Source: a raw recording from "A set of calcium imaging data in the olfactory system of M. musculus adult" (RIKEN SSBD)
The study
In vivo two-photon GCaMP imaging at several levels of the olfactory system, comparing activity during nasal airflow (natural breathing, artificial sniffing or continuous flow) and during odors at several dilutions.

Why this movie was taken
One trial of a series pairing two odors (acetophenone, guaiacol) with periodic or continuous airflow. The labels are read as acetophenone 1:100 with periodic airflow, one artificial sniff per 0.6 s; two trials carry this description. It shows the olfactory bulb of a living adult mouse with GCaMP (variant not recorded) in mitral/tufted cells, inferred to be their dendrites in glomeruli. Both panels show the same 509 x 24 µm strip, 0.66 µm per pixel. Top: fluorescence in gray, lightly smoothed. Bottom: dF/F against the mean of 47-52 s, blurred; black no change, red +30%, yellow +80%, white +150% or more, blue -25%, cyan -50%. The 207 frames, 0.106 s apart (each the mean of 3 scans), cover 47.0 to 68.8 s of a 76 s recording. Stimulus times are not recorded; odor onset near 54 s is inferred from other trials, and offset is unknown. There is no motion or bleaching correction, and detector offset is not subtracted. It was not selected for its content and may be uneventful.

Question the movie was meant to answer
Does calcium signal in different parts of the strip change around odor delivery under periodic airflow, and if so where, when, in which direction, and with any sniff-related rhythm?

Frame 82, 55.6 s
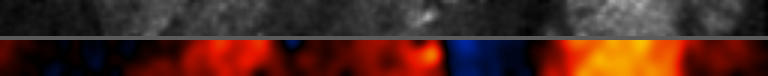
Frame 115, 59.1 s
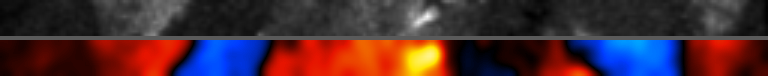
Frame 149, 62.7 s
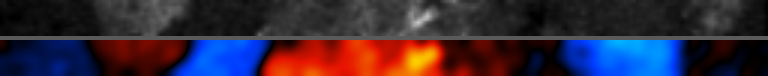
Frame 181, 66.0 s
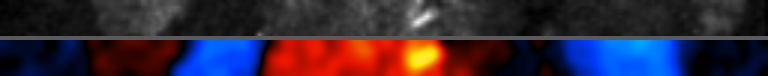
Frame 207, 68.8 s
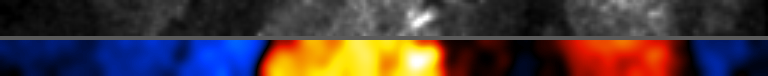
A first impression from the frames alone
Mid-strip bursts jump to a new phase at the probable end of odor while the airflow rhythm continues unshifted. Seen: the kymograph shows regular bursts to 60.0 s, a dark gap, then bursts from 61.0 s at the same 0.6 s period but about 0.4 s later in the cycle. The wide territory pulses at 60.2, 60.8 and 61.4 s without interruption. The relation changes from a lead of about 0.15 s to a lag of about 0.25 s or more, and holds for over 7 s. Established: lower odor concentration lengthens response latency. Inference: residual odor at lower concentration, or odor carried in another part of the artificial sniff, drives the later bursts. The notes say that they are absent under continuous airflow.

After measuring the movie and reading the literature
Odor ends, bursts jump within the sniff
In one mouse's olfactory bulb, a patch that pulsed with every artificial sniff of acetophenone kept pulsing after the odor probably ended, but at a different moment of the sniff, in both acetophenone trials and not in the guaiacol trial; leftover odor arriving at another moment is the likeliest cause but was not tested.

What is untested comes first: the end of odor is inferred, and nothing recorded odor, valve or nasal pressure. The timing change is seen; its cause is not.

Mitral and tufted dendrites follow air through the nose, and odor alters the strength and timing of each burst. Two bands, far left and far right, pulse every 0.60 s before, during and after odor with steady phase. Against that clock the mid-strip leads by about 0.15 s during odor. It peaks at 60.01 s, skips, dips below baseline, and resumes at 60.99 s, now lagging by about 0.25 s to the end. All 13 of 13 later bursts are at the new phase, and 0 of 8 odor bursts; the largest step at 45 other times is 0.05 s. The times the first reader gave for the 'wide territory' belong to the clock bands; the broad right band is silent then.

The other acetophenone trial repeats it, 13 of 13, with its sniff clock 0.18 s later in the frames. The one guaiacol periodic trial shows 0 of 13, and the three continuous-flow trials have no later bursts. Averaging, smoothing or splicing would not move one block of columns while 21 others in the same frames stay put.

Under continuous flow the odor response still pulses at 0.6 s, so odor itself is pulsed. Later bursts are 8-10 times the airflow response, share the odor-response map (r 0.98), and the broad band returns at the same late phase in 8 of 8 bursts over two trials. This favors acetophenone lingering and arriving in another part of the sniff, held at about 55%.

Several results speak against it. The left edge band responded to acetophenone but keeps its old phase in 23 of 24 later bursts. The neighbor converges in only 19 of 26. Under continuous flow the mid-strip falls below baseline instead of staying excited. A bulb-made rebound therefore stays open at about 23%. Longer latency at lower concentration explains only the 0.04 s creep: PMC4672005, the nearest paper opened, gives milliseconds and cites 50 ms for tenfold dilution. Whether the shift is a 0.4 s delay or a 0.2 s advance is undecided.

The source, probably Iwata et al. 2017, could not be read and may plot this. What is new against the papers opened is an abrupt, lasting post-odor shift in sniff phase, in one field and two trials with one odor. A photoionization trace at the nose, with the line purged at offset, would decide.

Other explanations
(a) Lower concentration lengthens latency, same inhalation phase (about 12%). For: lag creeps from +0.25 to +0.29 s as amplitude falls about 25%. Against: the step would be about 0.4 s; PMC4672005 reports median delays of 3-9 ms for threefold dilution and cites 50 ms for tenfold; guaiacol after-bursts fall to a quarter of odor amplitude with no jump.

(b) Bulb-intrinsic change: post-inhibitory rebound, OFF-type or re-phased airflow response (about 23%). For: trough below baseline at 60.74 s; suppressed territories; need for airflow; an odor-responsive band that does not jump. Against: 8-10 times the baseline airflow response, odor-like map, same late phase in the returning broad band.

(c) Odor delivery continues on a switched valve schedule (about 6%): untested; in all continuous-flow trials bursts stop at about 60.1 s.

(d) Sniff timing changed (under 2%): L1 and far unshifted in both trials.

(e) Motion, splice, bleaching, saturation, aliasing (under 2%): other columns in the same frames do not jump, and movie 51 repeats it with its sniff clock 0.18 s later in the frames.

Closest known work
Nearest opened: PMC4672005 (passages read): lower concentration and adaptation delay M/T responses in awake mice. Same direction only if the jump is a delay. Differs: milliseconds, during odor. Left as new: an abrupt shift of 0.2-0.4 s, after odor, lasting at least 7 s.

PMC3626767 (passages read): retronasal input is slower and smaller and might be recognizable by locking to exhalation. Same: odor in the other flow phase as an idea. Differs: steady flow, receptor axons, no switch after odor.

PMC3578271 (passages read): OFF responses in juxtaglomerular cells. Differs: transients at offset, not sniff-locked trains.

PMC6397952 (passages read): M/T cells signal sniff-to-sniff concentration decrements. Differs: no phase jump in those passages.

PMC7378796 and PMC13116878 (passages read): cite Iwata 2017 for sniff-locked calcium and airflow responses; nothing on a post-odor jump there. Iwata 2017: no PMC id found, not opened.

PMC5719977 (opening only, in search results): history-dependent mitral responses.

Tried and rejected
Broad right band as clock: rejected, no rhythm at 61-65 s. Shift in sniff timing: rejected. Recovery of the ordinary airflow response: rejected on phase and size. Concentration-latency alone: disfavored. Full convergence of all odor-responsive territories: rejected by the left edge band.

Processing: fields are 3-scan means at 0.106 s, smoothed, 8-bit, excerpted to 47.0-68.8 s and inferred in timing. Averaging blurs peaks equally before and after and cannot shift one set of columns in the same frames. Unsubtracted offset affects amplitude ratios, not phase. Saturated pixels are 0.07%. The cut at 68.8 s hides how the after-response ends. Raw scans were not available.

Source paper not found; two last searches were refused.

